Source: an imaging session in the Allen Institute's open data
# One visual cortex neuron, 131 of its inputs, and a probable echo of its own voice

Among the glutamate-sensing spots around one neuron in a mouse's visual cortex, one seemed to know when the cell fired. It tracked the cell body better than all the others combined. It was probably not an input at all, but a terminal of the neuron's own axon.

With that spot set aside, the total excitation sampled was a poor guide to what the cell did. Gratings and a noise pattern delivered about equal glutamate, yet the noise made the cell fire more than twice as often. Running raised firing with little change in mean input. A few inputs, some on separate branches, also behaved like twins fed by one axon.

All measurements here come from one neuron in one mouse during 65 minutes. Results from other work, and guesses, are marked as such.

## The cell and the experiment

A pyramidal neuron in the upper layers of primary visual cortex collects thousands of excitatory synapses. At each one, an axon from the thalamus or from another cortical cell releases glutamate. The neuron combines these signals with inhibition and turns a small part of them into spikes.

This neuron had the depth and spiny dendrites of a layer 2/3 pyramidal cell. It lay about 140 µm deep in the left primary visual cortex of a 16-week-old male mouse. It carried a fast green glutamate sensor, iGluSnFR4f, and a red calcium sensor, RCaMP3. A two-photon microscope scanned the cell body and nine stretches of dendrite more than 110 times a second, in two planes 23 µm apart. Calcium rose in all nine stretches when it rose in the cell body, as expected if they belong to one cell.

The sample holds 132 distinct glutamate sites, each roughly one synapse. The cell body produced 778 clear calcium events, about 12 a minute. These stand for firing, although they probably favour bursts and miss many single spikes. A site's glutamate signal is its glow above a moving baseline, and changes are given as percentages of its average. That average includes noise, so the percentages understate the true changes in release.

The mouse had no task, and ran on a wheel for 17% of the time. It saw gratings drifting in eight directions, 20 times each, separated by one second of grey. It also saw three clips from the film Touch of Evil, shuffled versions of the clips, and five minutes of "zebra noise", a pattern of shifting black and white stripes. Each movie was shown five times. Glutamate began to rise about 70 ms after a grating appeared, and the two planes stayed in step throughout.

## One site echoes the cell's own firing

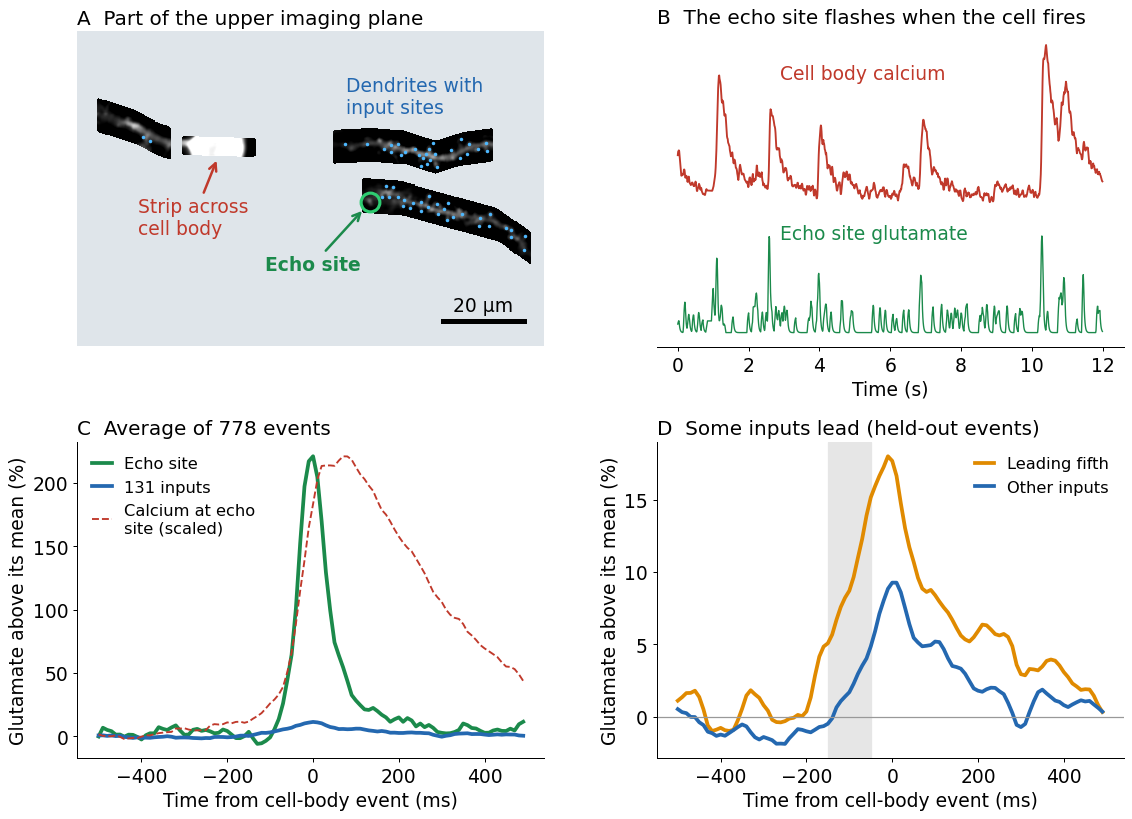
The echo site was an isolated bright bead beside a dendrite, 40 µm from the centre of the cell body (A). Of its 100 largest glutamate flashes, 93 fell within 100 ms of a cell-body event (B). Chance would give 4. The typical site gave 6, and the runner-up, perhaps a fainter echo, 35. During the average event the bead's signal reached 3.2 times its mean (C), and larger events came with larger flashes (rank correlation 0.60).

A shared liking for the same pictures does not explain this. When the cell fired at a given moment of the zebra movie, the bead flashed. When that moment came round again and the cell stayed silent, the bead stayed at its usual level. Red calcium light leaking into the glutamate signal is also a poor explanation. The flash lasted 70 ms at half height, whereas calcium in the same bead lasted 320 ms.

The likeliest reading is that a branch of the cell's axon passed through the field, and that the sensor on one terminal caught the glutamate it released. Other work shows that this sensor reports single spikes at the terminals of layer 2/3 cells (Nature Methods 2025, PMC12904790). The bead also had the largest firing-linked calcium rise of any site, which suits a terminal.

It could instead be an autapse, a synapse the cell makes onto itself. In slices of mouse prefrontal cortex, 11.5% of layer 2/3 pyramidal cells had these (Nature Communications 2018, PMC6244208). One overwhelmingly strong input is less plausible, but the axon was not traced and timing alone cannot exclude it.

The bead alone followed the cell body's calcium with a correlation of 0.43. A fitted mix of all the other sites reached 0.25 on held-out data. Counted as an input, it would have suggested that one synapse rules the neuron. It is left out below, which leaves 131 presumed inputs.

## A minority of inputs leads the firing

Average glutamate began to climb about 150 ms before a cell-body event and peaked 11% above its mean. The early rise was unevenly shared (D in the figure above). Between 150 and 50 ms before the event, up to 14 inputs were reliably raised, depending on how events are timed, and none was reliably lowered. The leading fifth of inputs, picked on one half of the events, supplied roughly 60% of the early rise in the other half. They rose by 7.6%, against 1.2% for the rest.

The 14 leaders lay on six of the nine stretches, so no single branch stood out. Nor were they a fixed trigger. None of them was strongly active just before about 40% of events, compared with 54% of random moments.

The plain sum of all inputs matched the cell's average zebra response poorly, with a correlation of 0.15. Giving each input its own weight raised this to 0.43 on held-out parts of the movie. But a mix from other branches imitated single inputs of comparable repeatability just as well, typically at 0.5. The inputs are thus varied enough to mimic many visual responses, and the fitted weights need not be the cell's own.

The leaders probably nudge the cell towards firing, but they need not be the strongest synapses. The sensor reports glutamate arriving, not the current it causes, and a leader may simply share the cell's visual preferences or fire with the true drivers.

## Zebra noise drives the cell far better than film

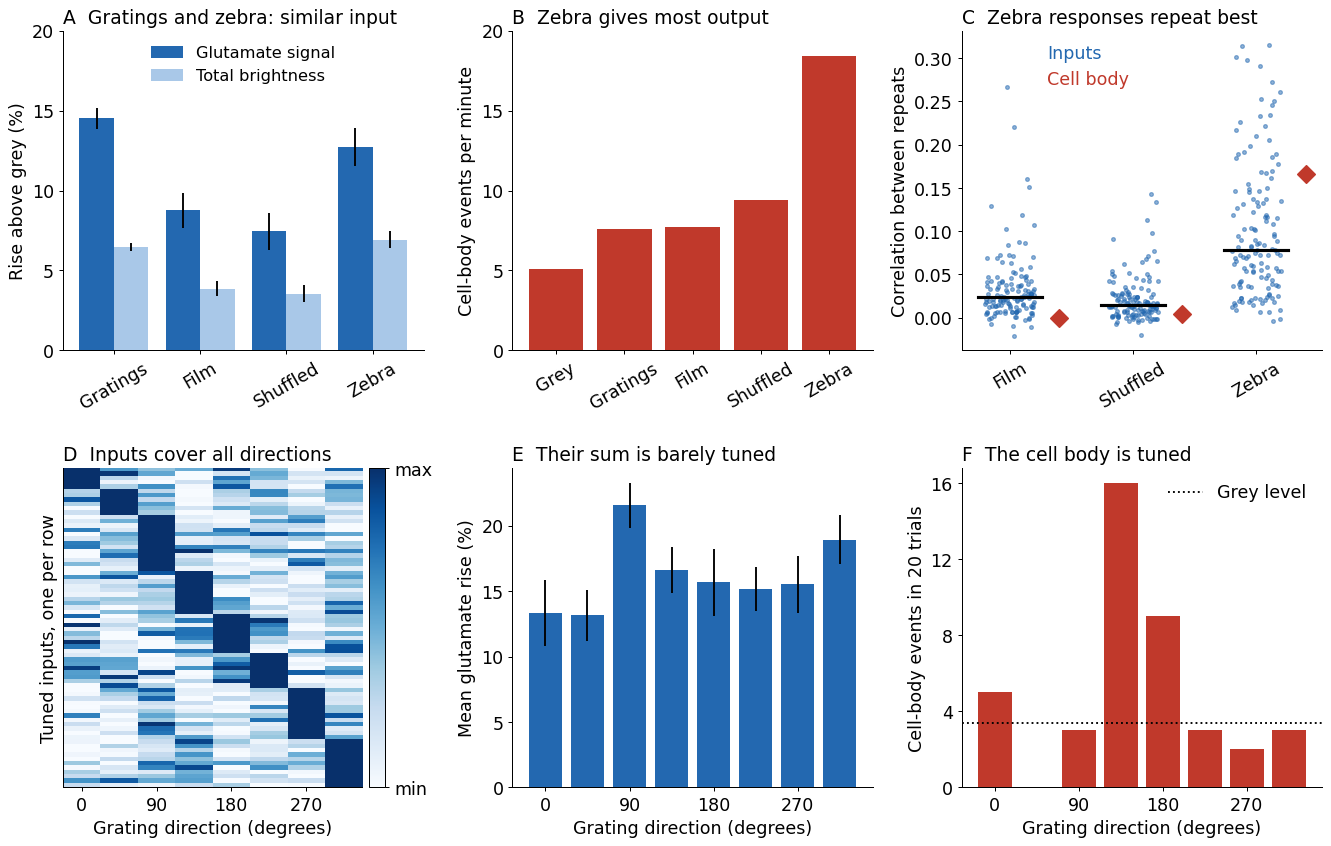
The cell produced 18.4 events a minute during zebra noise. It produced 7.7 during film, 9.4 during shuffled film, 7.6 during gratings of all directions together, and 5.1 during grey (B). Only the best grating direction did better, at 24. Every zebra showing beat the films played near it in time by at least 1.8 times, so slow drift is not the cause. The gap held when the mouse was still, at 16.9 against 6.7. Large flashes at the echo site gave a second readout and agreed, at 8.2 against 3.4 a minute.

Mean input explained only part of this (A). Relative to grey, and allowing for slow drift, glutamate was about 14% higher during gratings, 13% during zebra noise, 9% during film and 7% during shuffled film. The sites' total brightness, baseline included, rose by 6 to 7% for gratings and zebra noise and by under 4% for the films. Zebra noise thus delivered more glutamate than film, but about the same as gratings.

Zebra noise also controlled the timing of single inputs more firmly than film did (C). It drove repeatable responses in 126 of the 131 inputs, against 94 for film and 67 for shuffled film. The median correlation between two showings, in tenth-of-a-second steps, was 0.085, 0.025 and 0.016 respectively. Zebra noise beat film at 121 inputs.

These low values reflect measurement noise as well as variable release. With its slow calcium decay removed, the cell body repeated at 0.17 during zebra noise, about twice its median input, although a fifth of the inputs did better. During film its repeatability was near zero. Most inputs carried some information about the film, but little of it showed in the cell's output.

Pooling and a firing threshold could produce this contrast. Pooling averages away independent noise, and a threshold passes only the moments when the right inputs coincide. A guess is that the sharp edges of zebra noise supply many such moments and the film supplies few. The movies' contrast and fine structure could not be compared here, so this is not evidence of a dislike for natural scenes as such.

## The sampled inputs do not vote for the cell's preferred direction

Gratings excited 97 inputs and suppressed 7. Eighty-two were tuned for direction or orientation, and their preferences covered all eight directions (D). Most inputs, 109 of 131, pulsed in time with the two stripes passing each second. In 54 of the 82 tuned inputs, that pulsing exceeded the average rise. This is typical of cortical simple cells and of thalamic cells, which both care where the light and dark bars fall.

The cell body also pulsed with the stripes, and it was selective (F). Two neighbouring directions, 135° and 180°, drew 25 of its 41 grating events (p < 0.001 against shuffled directions). The best direction drew 16 events, and the opposite direction drew 3.

The summed input showed no such preference (E). It rose by 13 to 21% for every direction, with differences at the edge of chance (p = 0.06), and its largest value was at 90°. Only 21 of the 82 tuned inputs lay within 22.5° of the cell's preferred orientation, the quarter expected by chance. Timing did not supply a simple answer either. Inputs pulsed somewhat in step at the cell's best direction, but more so at the opposite one.

Unequal weighting is one candidate. Weights learned from zebra noise reproduced the cell's grating tuning with a correlation of 0.72, but this fell short of significance (p = 0.06), and a simpler weighting did worse. Inhibition, or synapses on unseen branches, could equally set the preference. A sample of 131 among thousands could also miss a modest bias.

## Inputs keep their preferences and fall back when the picture stops

The inputs were noisy but not fickle. Among 46 inputs that were clearly tuned in the first half of the session, preferred orientation moved by a median of 6° in the second half. Forty-three stayed within 22.5°. Across all tuned inputs, early and late trials agreed as well as interleaved trials did, with correlations of 0.80 and 0.81. The trial-to-trial variation therefore looks like unreliable spiking and release, plus measurement noise, around a fixed preference.

When a grating vanished, glutamate began to fall within about 70 ms. By 170 ms it was 7% below its grey-screen level, and it recovered over the next half second. No input gave a reliable burst at the offset. Nineteen direct switches from one movie to another, too few to reveal a small effect, produced no consistent surge either. The brief undershoot may reflect adaptation or lingering inhibition in the cells that supply these inputs.

## Distant sites can be twins while neighbours are strangers

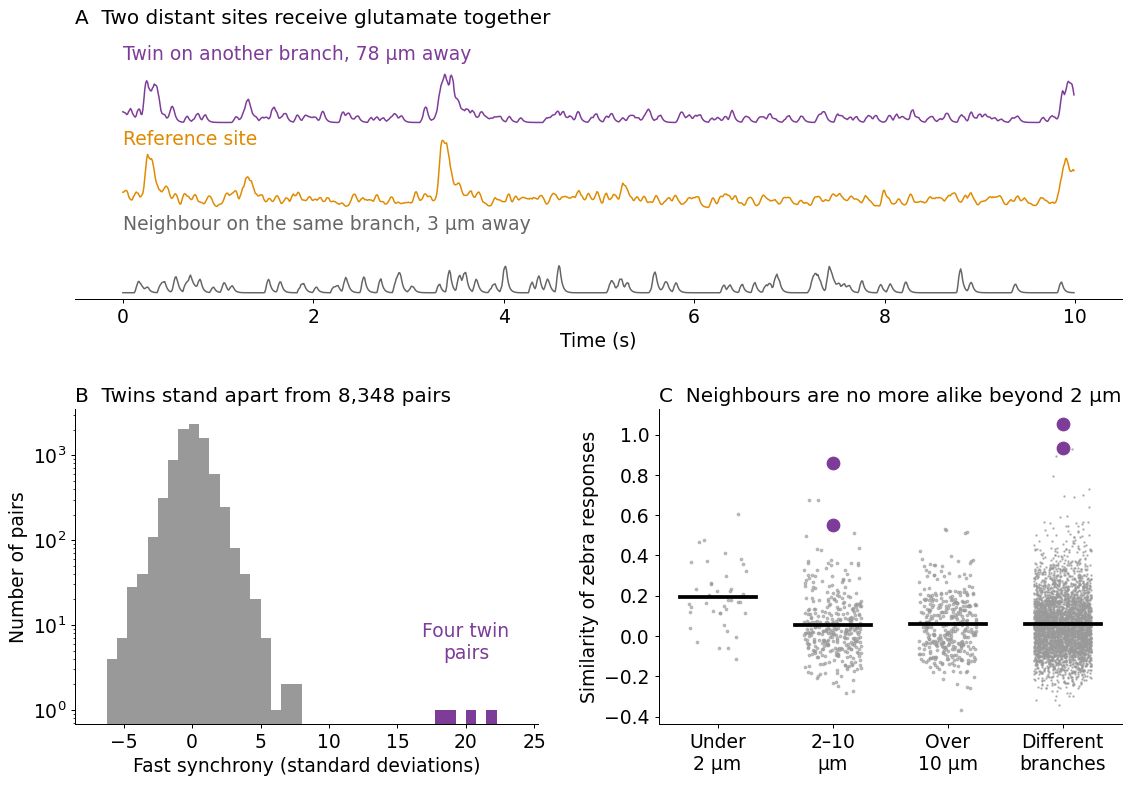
Among 8,348 pairs of well-separated sites, four stood far outside the rest in fast synchrony (A, B). They lay 18 to 22 standard deviations above the typical pair, and the next pair lay below 8. In these twins, 17 to 44% of one site's largest flashes had a partner within 20 ms at the other. The typical pair managed 0.8%.

Two twin pairs were local, 4 and 10 µm apart. One spanned 78 µm between different branches. The fourth joined the two imaging planes, too far apart in depth to be one synapse seen twice.

The stimulus did not create this synchrony. Twins stayed correlated during grey, at 0.16 to 0.21, when the typical pair was at zero. During zebra noise they correlated at 0.25 to 0.43 within a showing, but only 0.04 to 0.14 across showings. Brain movement is an unlikely cause, since it would affect many sites at once. Twins also liked the same moments of the movie. Their response similarity, on a scale where 1 means identical apart from noise, ran from 0.55 to about 1.

The probable explanation is one presynaptic neuron making two contacts, with each contact releasing glutamate on only some spikes. If so, at least 8 of the 131 sites share an axon with another sampled site, and one source can reach two branches at once. Two tightly synchronised neurons, or terminals of another labelled axon crossing the field, could look the same.

Ordinary neighbours had little in common (C). Sites 2 to 10 µm apart on one stretch had a response similarity of 0.06, the same as sites on different branches. Similarity rose to 0.20 only below 2 µm, where blurred light or spreading glutamate could account for it. One result leans the other way: grating tuning was slightly more alike within a stretch than by chance (0.06 against 0.03, p = 0.03). Any grouping by branch was weak. Other work in mouse visual cortex finds that neighbouring inputs do not cluster by orientation, although they tend to view overlapping parts of space (summarised in Nature Communications 2021, PMC8239006).

## Running raises output with little change in mean input

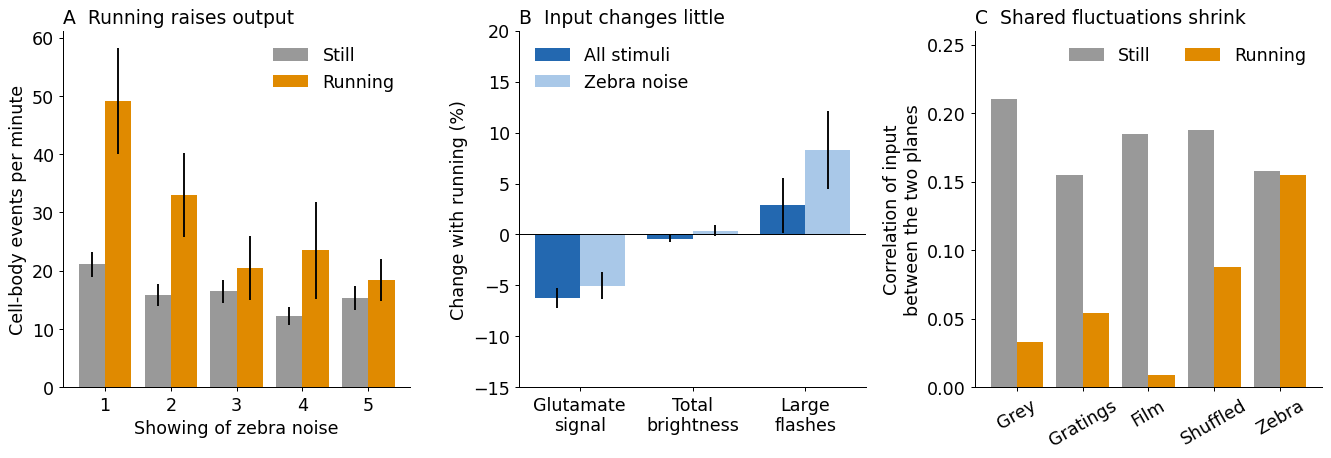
Running is known to strengthen the visual responses of layer 2/3 excitatory cells (eLife 2016, PMC5030095). This cell followed suit during zebra noise, going from 16.9 to 28.8 events a minute (p < 0.001 against time-shifted running).

Its sampled input changed little, in a direction that depended on the measure (B). Within the same stimulus blocks, the glutamate signal was 6% lower during running, but movement disturbs that signal and shifts its baseline. Total brightness changed by less than 1%. Large flashes became 3% more frequent overall and 8% more frequent during zebra noise, mostly in the first showing.

The extra firing may therefore reflect a change in how the cell answered its input. Neuromodulators or altered inhibition could do that, as could excitation on the upper dendrites, which were not imaged. A threshold could also magnify a small rise in large flashes. Running cannot be separated from arousal here.

The boost seemed to fade (A). Running multiplied the event rate by 2.3 in the first zebra showing and by 1.2 in the last. Outside zebra noise, it added about two thirds in the first half of the session and a tenth or two in the second. Shuffled film showed no overall boost.

Most zebra showings held only three or four running bouts, and the downward trend across them could be chance (p about 0.1). Part of it may also be technical. The largest calcium events halved in size over the hour while the accompanying echo flashes did not shrink, which points to a weakening calcium signal. If the fading is real, a guess is that running came to mark a smaller change in arousal as the hour went on.

## Running quiets the fluctuations that inputs share

In the still mouse, inputs across the dendrites waxed and waned together, mostly at rates below about 3 Hz. Outside zebra noise, the summed inputs of the two planes correlated at 0.20. During running this fell to 0.04, and during film it vanished (C). The shared fluctuation shrank in 18 of 19 blocks outside zebra noise. It also shrank between branches within each plane, so it was not merely hidden by added movement noise.

Zebra noise was the exception, with a correlation of about 0.16 in both states. The part of the shared signal that was locked to this movie kept its size during running, although it made up less than half of the total.

The probable source of the resting fluctuation is slow, cortex-wide activity during quiet wakefulness, which an active state suppresses. For this neuron, running meant about the same amount of sampled excitation, usually less of it arriving in common waves, and, most clearly early in the hour, more output.

